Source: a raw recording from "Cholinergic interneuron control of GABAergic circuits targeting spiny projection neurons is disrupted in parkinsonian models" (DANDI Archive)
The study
Cholinergic interneurons release acetylcholine in the striatum, where it acts on GABAergic interneurons that regulate spiny projection neurons. The authors compare this circuit in control mice and mouse models of Parkinson's disease.

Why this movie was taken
It is one of many repeated trials imaging electrically evoked acetylcholine release in control and Parkinson's-model slices; it was not chosen for what it shows and may be uneventful. This is a Parkinson's-model male C57BL/6 mouse (keywords: dopamine depletion), mouse 1, slice 3, field 3, trial 3, in a live 280 µm sagittal slice. Two-photon imaging (920 nm) of GRAB-ACh3.0, a membrane sensor that brightens when it binds extracellular acetylcholine. Left: fluorescence, fixed contrast. Right: dF/F against the 3 s before the pulse, -20% (black) to +150% (white). The field is a disc 50 µm across; the corners and central dot are unscanned. 240 frames, 0 to 12.28 s, about 0.05 s apart. One electrical pulse is logged at 4.95 s, from a bipolar electrode outside the field. Frames are smoothed over three, and the right panel also in space; flicker is photon noise. Motion and bleaching are uncorrected. The clip omits the end of the recording. Any drug in this trial is not stated here.

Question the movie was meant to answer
Does sensor fluorescence change around the single pulse, and if so when, where, by how much and for how long?

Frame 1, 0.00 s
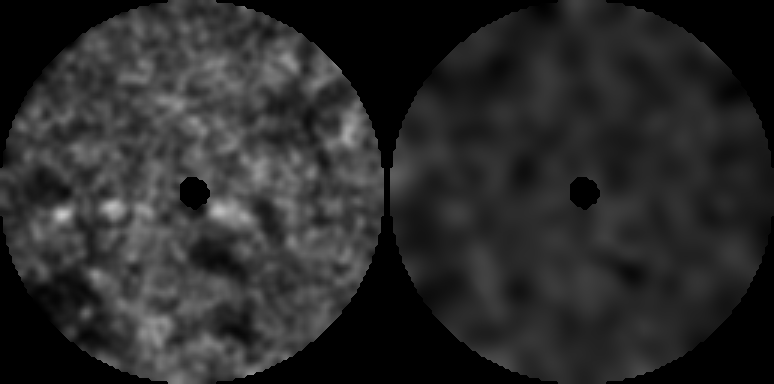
The striatal neuropil here is a dense mesh of axons, dendrites and fine processes, and cells expressing GRAB-ACh3.0 carry the sensor on their outer membranes, where it reports acetylcholine in the space between them. That acetylcholine comes mainly from cholinergic interneurons, a small population whose heavily branched axons fill the striatum; in slices many of them fire spontaneously. Acetylcholinesterase normally clears the transmitter quickly, while muscarinic autoreceptors restrain further release, though those on cholinergic interneurons are reported to be reduced after dopamine lesions (PMC11578179). Dopamine acting on D2 receptors also restrains these cells, a brake presumably weakened in this dopamine-depleted tissue. The single pulse at 4.95 s should excite cholinergic axons directly, so the sensor's rise and decay will reflect release against clearance, filtered by its own binding kinetics.

For now the tissue is unstimulated. Sensor membrane fills most of the field as fine, grainy signal, with several dark gaps of a few micrometres that are probably unlabelled somata, large processes or vessels, and a few bright spots that may be dense membrane or autofluorescent material. dF/F averages about 5% above the later reference, fairly evenly across the field, and its faint mottling fits photon noise, so no local release stands out. Because dF/F is relative, steady acetylcholine from ongoing firing could still be present without showing.

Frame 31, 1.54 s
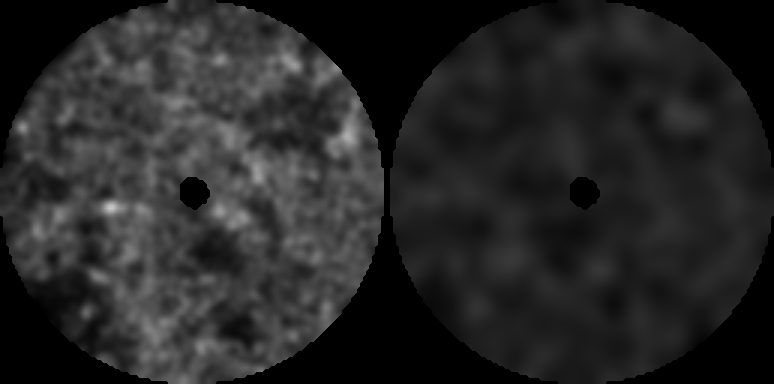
The cholinergic axons released no acetylcholine that the sensor could resolve as an event over this second and a half; the only shared change is a slow dimming. Averaged over the neuropil, dF/F slides from about 5% above the reference to about 1%, steadily and everywhere, while the faint patches shift from sample to sample instead of persisting in one place. The small brighter patch now at one of the dark gaps is probably noise, since little sensor there means few photons and an unstable ratio.

The slide is largest at the very start of imaging and slows afterwards, which fits early photobleaching of the sensor; a small fall in tonic acetylcholine as scanning begins could look the same. The gaps and brighter membrane patches hold their places, so drift of the slice is not needed. Interneurons may still be firing: asynchronous release from scattered axon sites, cleared quickly by acetylcholinesterase, could be too small to see here or be part of the steady baseline.

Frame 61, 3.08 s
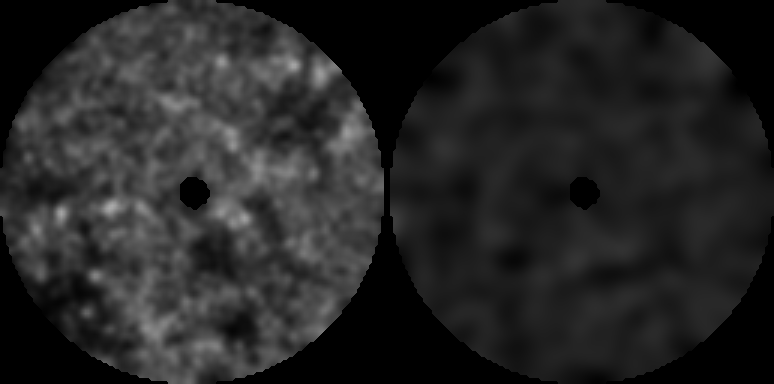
Acetylcholine around these processes stayed at its resting level, with no spontaneous, coordinated release that the sensor could resolve. dF/F stays close to zero across the neuropil, and its weak light and dark patches rearrange within a quarter second. GRAB-ACh3.0 typically takes some hundreds of milliseconds to dim after acetylcholine is cleared, so a sizeable release event should have lingered in one place over several of these moments. The small patch over the dark gap at 1.54 s was gone by 1.80 s, which supports reading it as noise.

From about 1.95 s the tissue is inside the reference window, so an average near zero is now built in; the informative part is the absence of a shared rise or dip. Loss of dopamine might be expected to loosen the D2 brake on cholinergic interneurons, but this trace cannot test that: steady tonic acetylcholine would be absorbed into the baseline.

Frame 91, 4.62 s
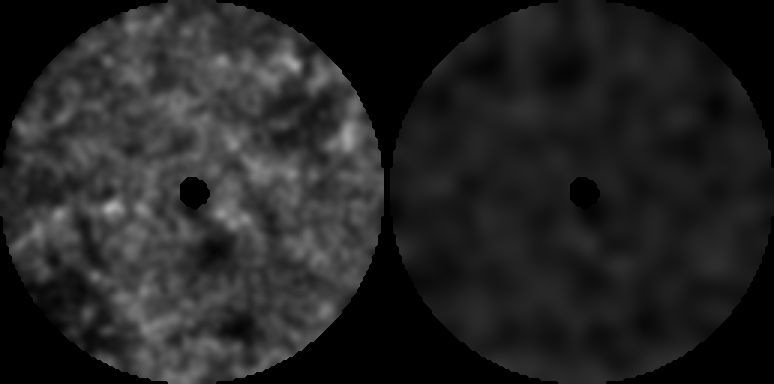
The tissue reaches the last third of a second before the pulse with extracellular acetylcholine still at its resting level. dF/F stays within about 2% of zero across the neuropil, apart from a slow dimming of under 1% per second that fits bleaching. The slightly darker patches at 4.62 s are no larger than the flicker between earlier samples, and none persists in one place, so they do not indicate a fall in acetylcholine.

This quiet run matters for the coming response, because release depends on what the axons did just before. Muscarinic autoreceptors can restrain release after earlier activity, although those on cholinergic interneurons are reported to be reduced after dopamine lesions (PMC11578179), and in other striatal slices a single cholinergic interneuron driven every 5 s released acetylcholine reliably each time (PMC10611775). No synchronized release large enough to resolve has occurred here in more than four seconds, so the axons have probably had time to recover from any earlier large event, although unresolved tonic firing could still hold release partly depressed. The unlabelled gaps and bright membrane patches keep their positions, so a shared rise after 4.95 s would be hard to attribute to drift of the slice.

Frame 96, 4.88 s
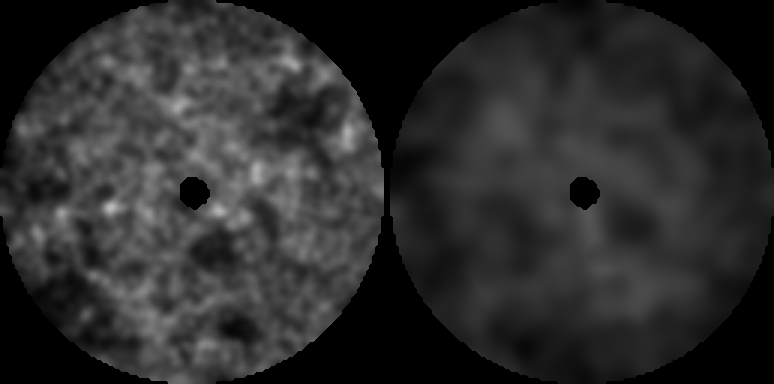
Cholinergic axons have probably just begun releasing acetylcholine in response to the pulse. After staying flat through 4.83 s, dF/F rises at 4.88 s by very roughly 15-25% across the central neuropil, with little change at the rim. The rise is broad and appears everywhere in the centre together, unlike the earlier flicker, and sensor-bearing membrane also brightens slightly while the unlabelled gaps hold still, so drift does not explain it.

The apparent lead over the pulse at 4.95 s is best explained by the three-frame smoothing, which mixes in the next scan, during which the pulse arrives; spontaneous release just beforehand is less likely. That averaging also dilutes the first rise. The central bias need not mean more release there: if the scan reached the rim before the pulse and the centre after it, the same pattern would result. A broad onset fits many axon sites firing together, but one sample cannot yet map them.

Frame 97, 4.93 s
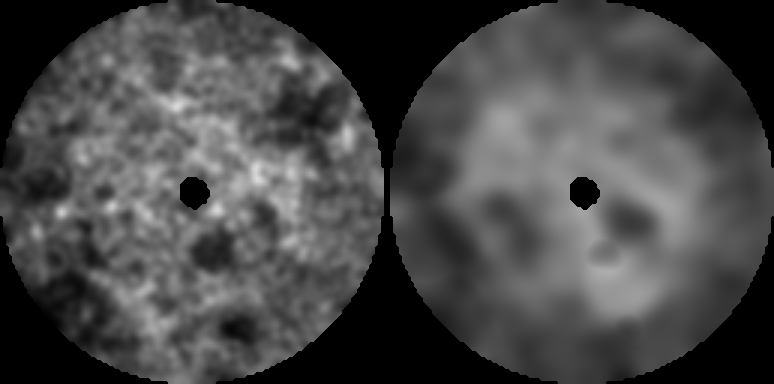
Acetylcholine release is now clear: cholinergic axons across the field have fired together, and dF/F across the central neuropil climbs in one sample from about 20% to roughly 60-70%, with rim tissue at about 25%. Raw fluorescence rises too while the gaps stay fixed, so sensor binding explains this, not drift. The steep climb partly reflects sensor kinetics and smoothing, which still mixes in a pre-pulse scan, so the true rise is probably sharper and larger.

The rim's lag still fits scan order; if it catches up over the next samples, no central release hotspot is needed. Within the responding centre, a few micrometre-sized patches rise much less, and two were already weaker at 4.88 s. These two, left and right of the centre, both overlie spots that were among the brightest at rest, which fits autofluorescence or sensor unable to reach extracellular acetylcholine; fewer nearby release sites remain possible. The gap below the centre brightens somewhat, probably through blur from surrounding membrane.

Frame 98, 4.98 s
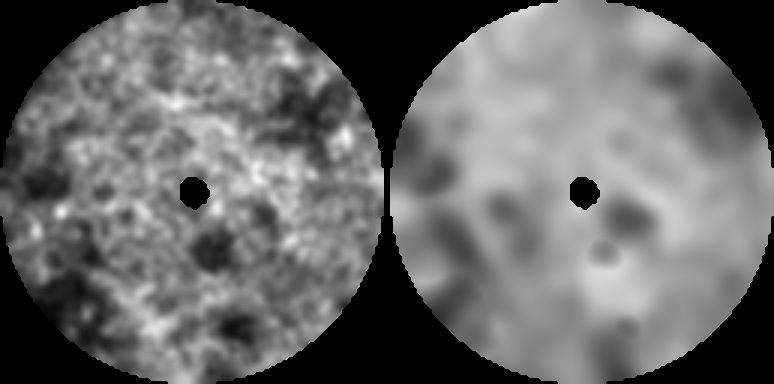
Acetylcholine released by the cholinergic axons is now reaching sensor membrane across the whole field. dF/F stands at roughly 85-95% over the central neuropil, and the rim is catching up, jumping from about 25% to about 70-75% while the centre gained only about another 25%. That supports scan order as the cause of the earlier central bias, so neither a central hotspot nor a wave spreading outward is needed. Such uniformity fits many release sites firing together within a dense axon mesh, with acetylcholine from neighbouring sites overlapping. The centre's smaller step may mean sensor binding is nearing its peak, although smoothing also shapes this ramp.

Several patches stay well below their surroundings, at only about 20-60%. Those near the rim lie in or beside unlabelled gaps, where little responsive membrane and background light would dilute dF/F. The weak patches left and right of the centre instead sit on spots that were already bright at rest, so unresponsive light probably inflates their baseline and dilutes the ratio. Locally sparse release remains possible.

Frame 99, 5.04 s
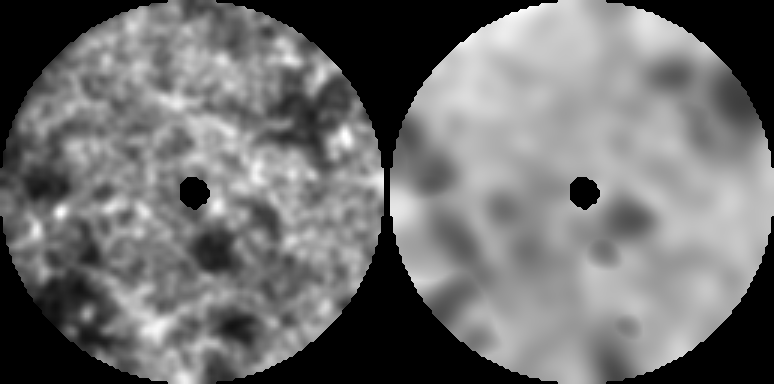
Acetylcholine binding to the sensor has probably reached its peak, about 0.1 s after the pulse. Over most of the central neuropil dF/F has stopped climbing and slips by a few percent, holding near 85-90%, while the rim gains another 20% to reach about 90-95%. By now the smoothing no longer includes any pre-pulse scan, so the plateau is more trustworthy than the ramp before it. The axons' release has probably already ended, and sensor still bound to acetylcholine keeps the signal up while acetylcholinesterase clears the transmitter. The plateau need not mean saturation, because GRAB-ACh3.0 can brighten considerably more than this in other preparations.

The rim's late gain still fits its earlier place in each scan, and centre and rim each peak at about 90%, so release need not be stronger at the edge. The strongest patch in the lower neuropil loses some of its excess, so it does not establish a release hotspot. The weak patches stay put, including one just right of centre at about 35%, which favours fixed local differences in sensor, background or release over noise.

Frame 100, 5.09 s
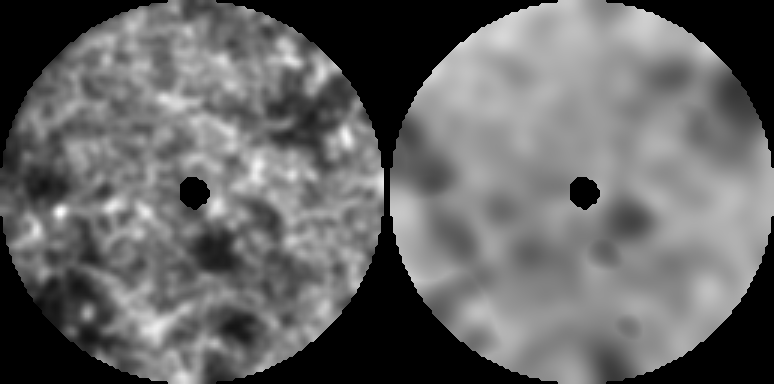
Acetylcholine clearance now appears to outpace release, and the sensor has begun to lose its bound transmitter. dF/F over the central neuropil slips from about 85-90% to roughly 70-75% in one sample, and the rim also dims, from about 90-95% to 80-85%. The fall is shared across the tissue, larger than the earlier flicker, and the raw signal dims a little while the gaps hold still. Bleaching was too slow before the pulse to explain it.

Acetylcholinesterase has probably removed much of the free transmitter already, so the dimming would largely track unbinding from GRAB-ACh3.0; one step cannot give a decay rate. The centre led the rise and now leads the fall, which strengthens scan order as the reason for both and argues against faster clearance there. The weak patches fade with their surroundings but keep their places, including the one right of centre near 30%, which still favours fixed local differences.

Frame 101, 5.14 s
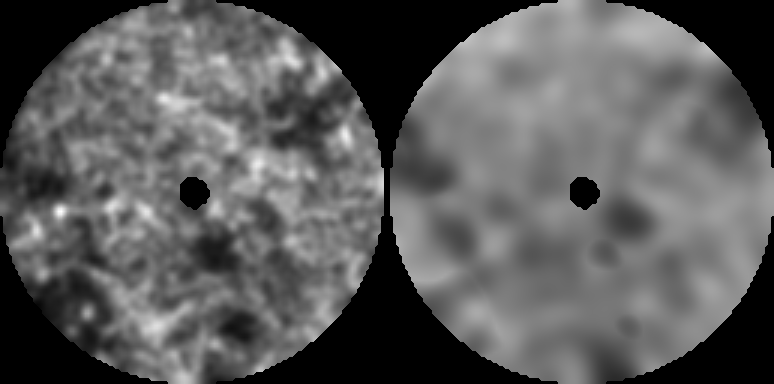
Acetylcholine is still leaving the sensor, and a second step of similar size makes this a sustained decay rather than a brief dip. dF/F across the central neuropil falls from about 70-75% to roughly 60%. The rim drops too, from about 80-85% to 65-70%. With the rim now falling by as much as the centre, its remaining excess fits its earlier place in each scan, which catches it before it has decayed as far.

The loss is close to a fifth of the signal per sample, which would suggest a time constant of roughly a quarter second, only provisionally after two smoothed steps. That lies within the few-hundred-millisecond range expected for GRAB-ACh3.0, so no prolonged release is needed; free acetylcholine has probably fallen faster than the sensor shows. The brighter patch in the lower neuropil fades with its surroundings, so nothing there is releasing noticeably longer. The weak patch right of centre, now near 20-25%, keeps its place.

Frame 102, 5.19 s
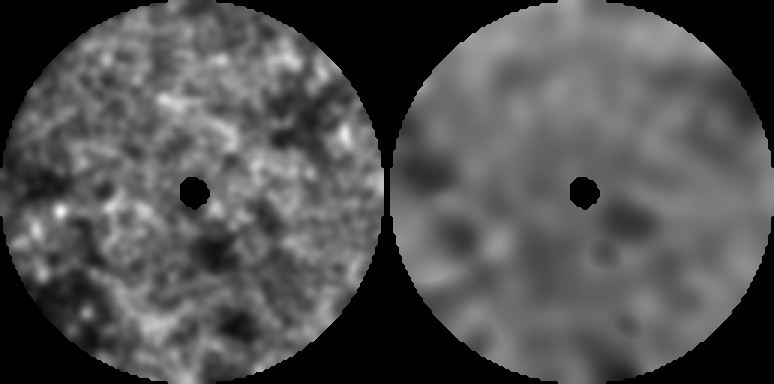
Acetylcholine keeps unbinding from the sensor, and no second phase of release interrupts the decline. dF/F in the central neuropil falls from about 60% to 45-50%, while most of the rim drops from about 65-70% to 55%. The central loss is again about a fifth or slightly more of the remaining signal, so the provisional time constant of roughly a quarter second still holds. About 0.25 s after the pulse, the centre has lost nearly half its peak. Both sensor unbinding and transmitter clearance can shape this pace: in other striatal slices a drug that inhibits acetylcholinesterase prolonged the decay of the same sensor without raising its single-pulse peak (PMC13449880). The decay is therefore not a direct measure of acetylcholinesterase activity in this dopamine-depleted tissue.

The weak patch right of centre falls only to about 15-20%, a small absolute loss that fits a locally scaled-down response with similar timing. A small patch beside the weak area in the lower left now stands out from its dimming neighbours, but one sample cannot separate lingering acetylcholine there from noise.

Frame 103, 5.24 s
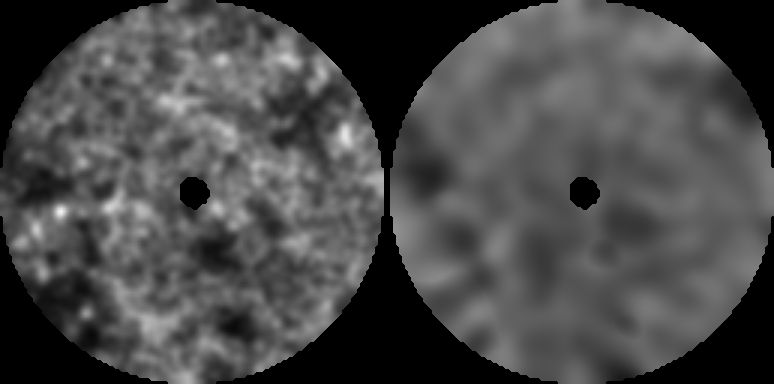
Acetylcholine is still leaving the sensor across the whole field, with no sign that the axons have released more. dF/F in the central neuropil falls from about 45-50% to 35-40%, and most of the rim drops from about 55% to 45%. Each absolute step is shrinking while the fractional loss stays near a fifth, as expected for roughly exponential unbinding. Less than half the central peak now remains about 0.3 s after the pulse, so the quarter-second estimate still holds.

The weak patch right of centre stays near 15-20% while its surroundings dim, so its contrast is fading. That fits a small response nearing its floor, though noise could hide a further small fall. The small patch in the lower left remains above its neighbours but dims with them, which weakens the case for lingering release there. With the signal falling, flicker makes up more of the remaining mottling, so new faint patches say little about individual release sites.

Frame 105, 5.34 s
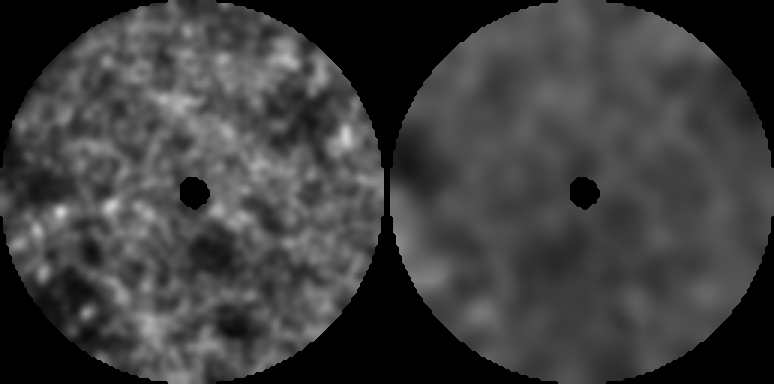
Acetylcholine continues to leave the sensor, and the cholinergic axons show no resolvable second release. Over about 0.1 s, dF/F falls in two steps from about 35-40% to 25% across the central neuropil, and from about 45% to 30% around most of the rim. Both lose roughly a third, as the quarter-second estimate predicts. The shrinking rim-centre difference also fits one decay sampled at slightly different times, with no need for slower clearance at the rim.

The weak patch right of centre, still near 15-20%, now barely differs from its surroundings, so it gives no evidence of distinct clearance kinetics. Two small patches in the lower left remain at about 50-60%, twice the field average and well beyond the flicker there, so their decay is locally slower. Longer-lasting acetylcholine is possible, but they lie near unlabelled gaps, where a dim baseline or a shift of a tenth of a micrometre makes dF/F less reliable. The neuropil remains above baseline about 0.4 s after the pulse, so recovery is incomplete.

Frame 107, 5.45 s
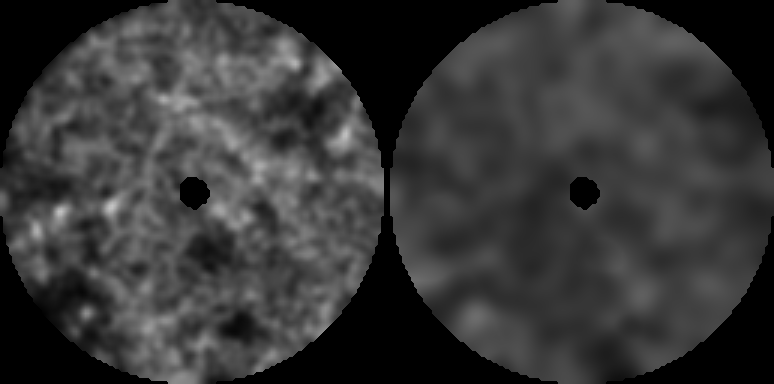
Acetylcholine keeps unbinding from the sensor toward the resting state, and the cholinergic axons add no resolvable release. Over 0.1 s, dF/F eases from about 25% to just under 20% across the central neuropil, and from about 30% to 22% around most of the rim. This loss of a little over a quarter is slightly less than a quarter-second time constant predicts, a first hint that the decay is slowing into a tail. About a fifth of the central peak remains 0.5 s after the pulse.

The two lower-left patches are dimming too, both to about 40%. Their decline argues against continued strong local release, though slower clearance or an unstable ratio beside the unlabelled gaps remains possible. A dark patch over the gap at the left rim, near or below baseline at 5.34 s, largely blends into its surroundings, which fits noise where sensor is sparse rather than a local fall in acetylcholine.

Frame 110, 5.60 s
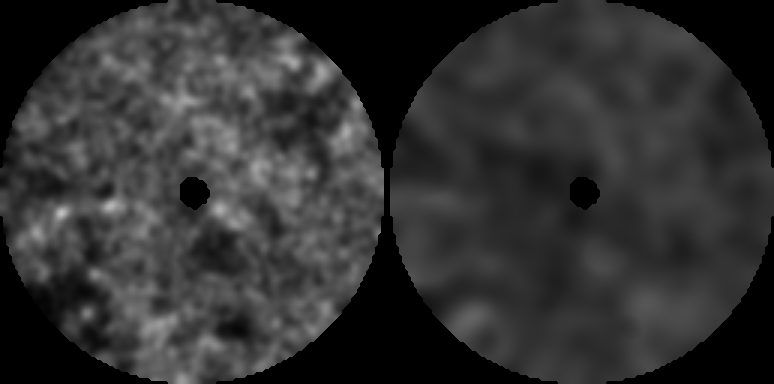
Acetylcholine is still unbinding from the sensor about 0.65 s after the pulse, but the decline is now clearly slowing. Over 0.15 s, dF/F slips from just under 20% to about 12% across the central neuropil and from about 22% to 16% around much of the rim. That loss of about a third falls short of the nearly one half that a quarter-second time constant predicts, so a slower tail has begun to show. Lingering acetylcholine, late asynchronous release or slowly unbinding sensor could each supply it, while the smooth fall gives no sign of a fresh shared release.

Tissue just left of the centre darkens first, lying close to baseline by 5.55-5.60 s. It has run below the field average in every sample since about 5.1 s, more than its slightly different scan time would explain, so noise alone is unlikely; somewhat faster local clearance or a missing tail there is possible. In the lower left, the patch nearer the rim is blending in, while the other remains at about 35%. That difference could be an unstable ratio beside the sensor-poor gap, without excluding slower local clearance.

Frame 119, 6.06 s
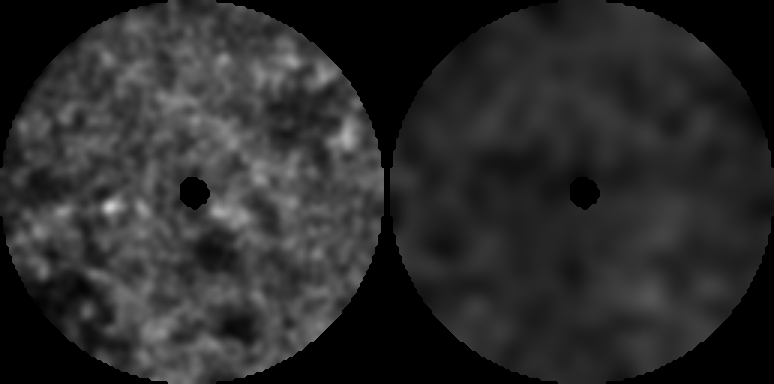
Acetylcholine has now largely left the sensor, but the neuropil is still slightly above its resting state about 1.1 s after the pulse. Averaged over the field, dF/F sinks from about 14% to 10% by 5.75 s and then only slowly to about 7% by 6.06 s. A quarter-second time constant predicts only a percent or two by now, and the field average fluctuates by less than 1%, so a slow tail is real even though single patches are lost in flicker. It could be lingering acetylcholine, asynchronous release or a slowly unbinding fraction of sensor; bleaching would push the signal the other way. The cholinergic axons show no resolvable rebound release, and no shared dip below baseline suggests a pause in tonic release.

The lower-left patches have faded into their surroundings, which argues against sustained release there. Tissue left of centre stays nearest to baseline, so it shares least in the tail. Neuropil in the lower right stays slightly brighter through several samples, at about 10-20%; slower local recovery is possible, but the excess is close to the flicker.

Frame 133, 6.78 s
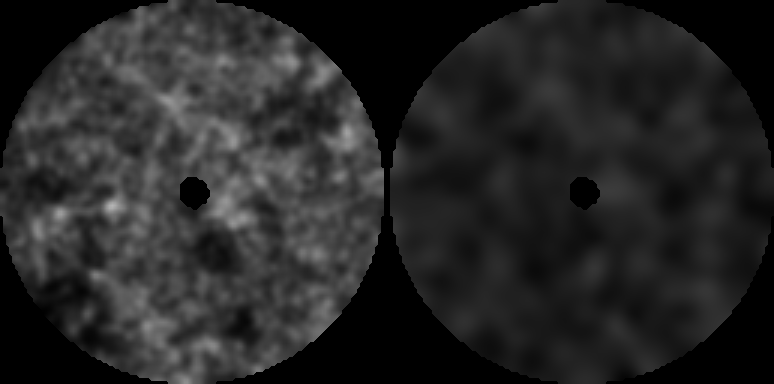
Extracellular acetylcholine is back at, or within a percent or two of, its resting level about 1.8 s after the pulse, and the cholinergic axons have released no resolvable second burst. Averaged over the neuropil, dF/F eases from about 7% to 2% by 6.5 s and to about 1% by 6.78 s. This is the end of the slow tail, from lingering acetylcholine or slowly unbinding sensor; the average resolves it, but individual patches do not, and the sensor alone cannot say which cause applies.

The brighter neuropil in the lower right lasts through 6.17 s, then fades into its surroundings by about 6.4 s, so any slower recovery there was brief and weak. A small patch beside the gap below the centre recurs from 6.53 to 6.78 s at about 10%, where sparse sensor makes the ratio unstable; a local release site is less likely. No shared dip below baseline appears, so the sensor gives no sign of a pause in tonic release, although a shallow one could be hidden.

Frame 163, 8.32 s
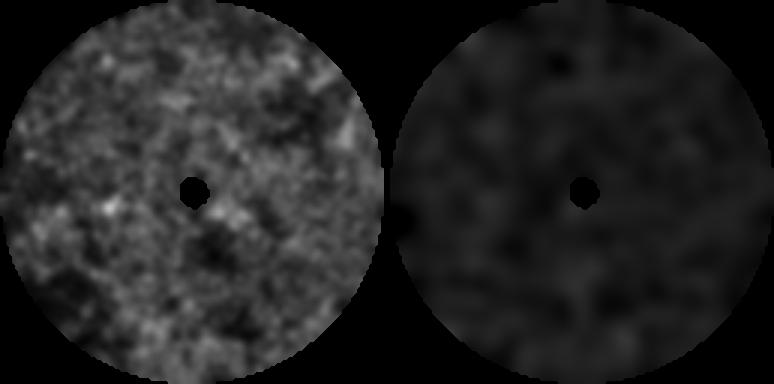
Extracellular acetylcholine stayed at or very near its resting level from about 1.8 to 3.4 s after the pulse, and the cholinergic axons produced no resolvable delayed release. dF/F remains close to zero across the neuropil. Faint light patches change place between samples, and the one beside the gap below the centre does not hold steadily, so it gives no support for a local release site.

Brief dark patches at 7.04 and 7.30 s lie in or near the sensor-poor gaps, and others at 8.32 s are similarly isolated, which fits unstable ratios and noise better than local falls in acetylcholine. Averaged over the field, dF/F slides from about 1% to 2-3% below the reference by 8.32 s. That is larger than the flicker of the average, but continued bleaching at the pre-pulse pace would account for it, along with the last of the slow tail, so it is not evidence of a pause in tonic release. The evoked response therefore looks like a single transient with no sustained component of more than a few percent; whether the axons have recovered their capacity to release cannot be judged without another pulse.

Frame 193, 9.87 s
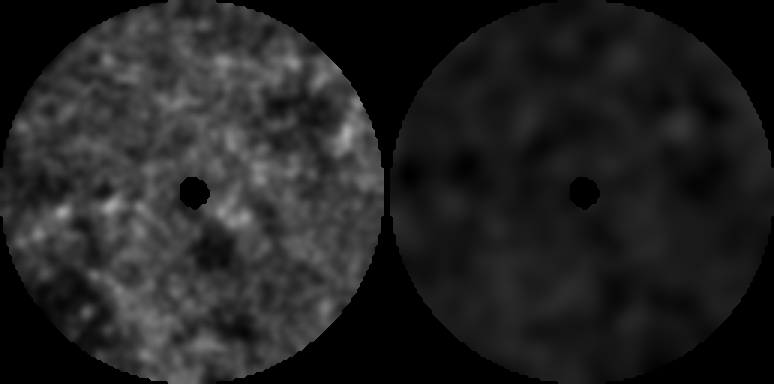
Extracellular acetylcholine stayed at its resting level from about 3.4 to 4.9 s after the pulse, and the cholinergic axons produced no resolvable late or spontaneous shared release. dF/F remains around zero, or at most a few percent below it, across the neuropil. The slight darkening I raised at 8.32 s does not clearly deepen, so it gives no support for a developing fall in tonic acetylcholine, though slow bleaching of a percent or two could be hidden.

Dark patches near the left-hand and lower-left gaps shift or vanish between samples, including the pair near the left rim at 9.87 s. That fits an unstable ratio where sensor is sparse, not local loss of transmitter. The neuropil now looks as quiet as before the pulse. Scattered, asynchronous firing by cholinergic interneurons could continue unseen, so this quiet does not show that they are silent or that dopamine depletion has left their tonic activity unchanged.

